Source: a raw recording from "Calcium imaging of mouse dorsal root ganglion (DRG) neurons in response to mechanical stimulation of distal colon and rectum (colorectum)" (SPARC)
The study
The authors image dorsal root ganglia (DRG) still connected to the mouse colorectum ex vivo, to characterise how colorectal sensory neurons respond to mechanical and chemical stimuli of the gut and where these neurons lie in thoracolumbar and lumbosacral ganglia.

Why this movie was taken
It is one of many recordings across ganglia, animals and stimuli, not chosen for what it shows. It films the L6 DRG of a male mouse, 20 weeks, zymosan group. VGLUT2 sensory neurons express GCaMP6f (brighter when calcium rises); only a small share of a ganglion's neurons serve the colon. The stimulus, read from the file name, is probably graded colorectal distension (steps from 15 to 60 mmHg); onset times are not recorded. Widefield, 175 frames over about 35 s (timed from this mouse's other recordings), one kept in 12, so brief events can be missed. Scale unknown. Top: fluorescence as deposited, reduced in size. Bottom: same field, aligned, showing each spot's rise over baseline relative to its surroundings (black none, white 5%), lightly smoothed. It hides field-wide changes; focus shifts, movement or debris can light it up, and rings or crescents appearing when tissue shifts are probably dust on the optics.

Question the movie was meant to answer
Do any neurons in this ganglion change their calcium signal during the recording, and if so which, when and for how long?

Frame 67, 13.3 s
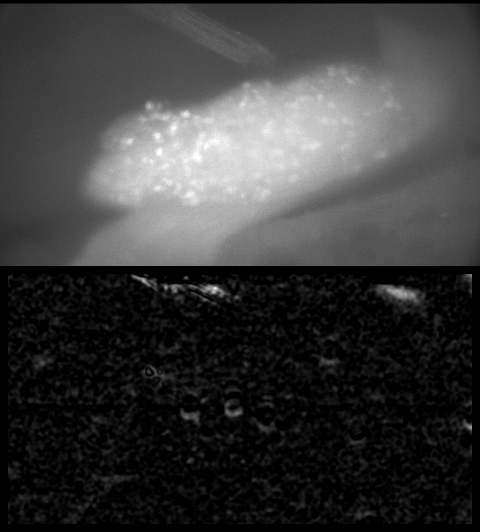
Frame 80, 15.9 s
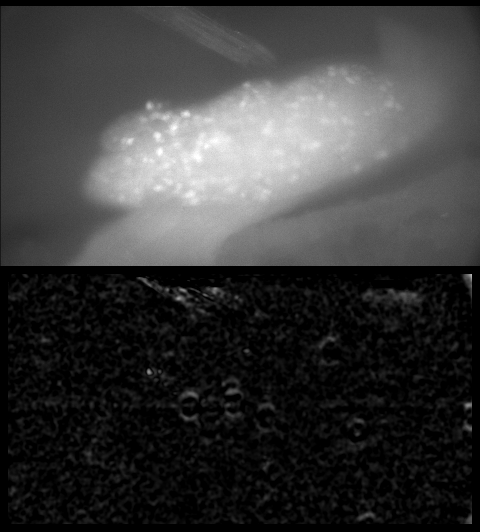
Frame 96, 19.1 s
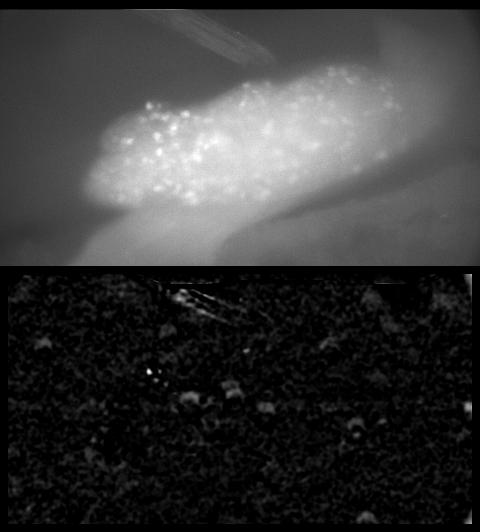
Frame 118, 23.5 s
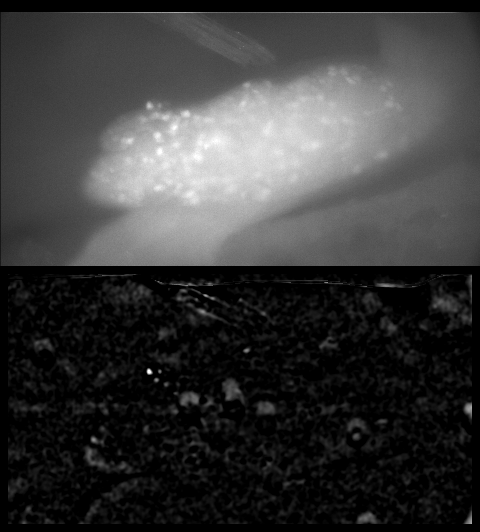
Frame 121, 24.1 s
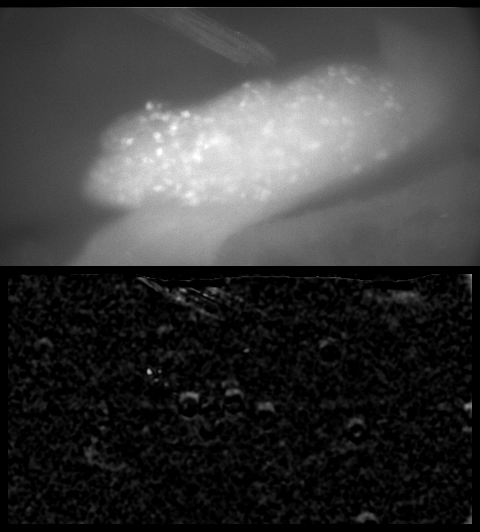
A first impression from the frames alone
The neuron's three onsets fall near a 6.6 s schedule of distension releases, including a predicted release of a first step too weak to move the ganglion. Seen: the soma begins to brighten at about 10.7, 23.9 and 30.6 s, intervals of about 13.2 and 6.7 s. The ganglion is pulled at about 12, 18.7 and 25.1 s and starts to ease back at about 17, 23.7 and 30.0 s. Inference: if four equal steps were given, as in the published 15, 30, 45 and 60 mmHg protocol with 5 s steps, extrapolating back by one period puts a nearly motionless first step at about 5.5 to 10.5 s. The first burst would then also follow a release, instead of counting against an off-response as the notes took it. Each onset comes a few tenths of a second after a seen or predicted release. Against it: the release near 17 s gave no clear response, the pattern was found after the fact with three events, no pressure was logged, and the neuron was silent in a second recording with a similar staircase.

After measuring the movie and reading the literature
Gut nerve cell brightens after some distension releases
In one recording a single sensory neuron brightened shortly after three of four releases of gut distension, but after none of four in a sister recording and also at unexplained times, so chance bursts remain as likely as a true response to release.

The tests that would settle this cannot be run here: there is no valve or pressure log, and every step lasts about 5 s, so release cannot be separated from a fixed delay after the step. The test that could be run, repetition, came out against it: the neuron followed 3 of 4 releases in this movie, 0 of 4 in the sister recording, 3 of 8 in all.

What is seen is real brightening of one cell-sized spot in an L6 ganglion, from about 10.9, 24.1 and 30.8 s, by 1.7, 2.2 and 6%. Movement is an unlikely source: at the same displacement the spot is at 0.3% around 17 s, 1.8% around 24.5 s and 4.5% after 31 s. At releases 3 and 4, however, one of 80 control points changed as much. The timing is present in the unsmoothed top panel, so the bottom panel's processing did not create it.

The reader's inference of a weak first distension holds up. The border left by the authors' alignment, plus residual shift, reveals a 1.3-pixel pull building to about 10.5 s and then easing. The three later releases predict that release at 10.48 s. The sister recording shows four steps with nearly the same timing, and S1 in another mouse has the same period, matching the published 5-s steps.

The onsets follow releases 1, 3 and 4 by 0.3-0.8 s. Chance gives p about 0.01 over several onset thresholds, or 0.02-0.03 if any phase would have counted, uncorrected for a pattern found afterwards. Release 2 is null. None of six other clear cells in two distension recordings repeats the pattern; one fires once, after the last release.

The same soma is also active in both shear recordings, fading from time zero in one and rising from 26.3 s in the other. If that is shear sensitivity, outflow on release would be a simple mechanical cause, since mucosal afferents fire briefly to stroking or compression. But shear times are unknown and the cause is untested; the same bursts fit irregular activity of the neuron's own.

I put chance alignment at about 46%, release at about 40%, delayed step response at about 10% and artefact at about 4%. The nearest paper, PMC7991386, gives the protocol and classifies cells by pressure and shear; the passages read mention no release response, and its figures could not be seen. Searches of open papers found none. What is left as new is one cell's timing in one recording.

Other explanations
1. Irregular bursts of the neuron's own, lined up by chance (about 46%). For: activity at 0 s in Lyr1_3s, onset at 26.3 s in Lyr0_3s, silence in Lyr0_2d, and another L6 cell bursting at 0.8 s, before any step; zymosan-group animal. Against: p about 0.01 for release, 0.02-0.03 for any phase, both uncorrected.
2. Response delayed about 5.5-5.8 s from step onset (about 10%). With a fixed 5-s hold this cannot be separated from release; the same data give p = 0.26 for a 'soon after step onset' rule, but that does not exclude a fixed long delay. For: some S1 cells fire late in a step.
3. Gut contraction after release: part of the release reading, not testable here; nifedipine was in the bath of the earlier version of this preparation.
4. Movement, focus shift or dust (about 4%). For: 1 of 80 control points changes as much at releases 3 and 4. Against: 0 of 80 at release 1, matched displacement, compact shape.

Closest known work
Nearest: PMC7991386 (opened), same preparation and step protocol; distension, shear and mixed classes, none defined by release. What is left as new is only this one neuron's timing in one recording.
PMC6513768 (opened): same group, 791 afferents, L6 with 29% mucosal and 18.4% muscular-mucosal cells, same 5-s steps; no release class in the passages read.
PMC6288476 (opened, review): mucosal afferents are generally silent at rest and fire briefly to light stroking or compression, which fits shear from outflow but argues against long unprompted bursts in a mucosal cell; no release discharge in the passages read.
PMC3791392 (opened): stretch-activated signals in rectal afferent endings; nothing on release in matched passages.
PMC5298880 (opened): irregular spontaneous firing in human rectal nerves with quiet periods up to 30 s; supports the chance rival, but multi-unit and human.
PMC4630284 (opened): mechanosensitive enteric neurons, a different cell type; no release response found.

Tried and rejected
Movement, focus or dust as the source: made unlikely, not excluded at releases 3 and 4, by 80 control points and equal-displacement comparison.
Repeated or spliced frames: no near-zero frame differences.
Processing: the timing is present in the top panel, measured without time smoothing, so the bottom panel's smoothing and scaling did not make it; reduction and the authors' alignment could alter size slightly. One frame in 12 gives 0.2 s timing and may miss brief events.
Invented first step: rejected, seen in sub-pixel movement and in the sister recording.
Lyr0 and Lyr1 as simultaneous focal planes: rejected, first-step movement is about 4 versus 1.3 px and timings differ by 0.2-0.5 s.
Response at release 2: not found.
Shear timing from movement: not recoverable.
Needed but impossible here: valve or pressure log, steps of varied length, release with and without outflow.

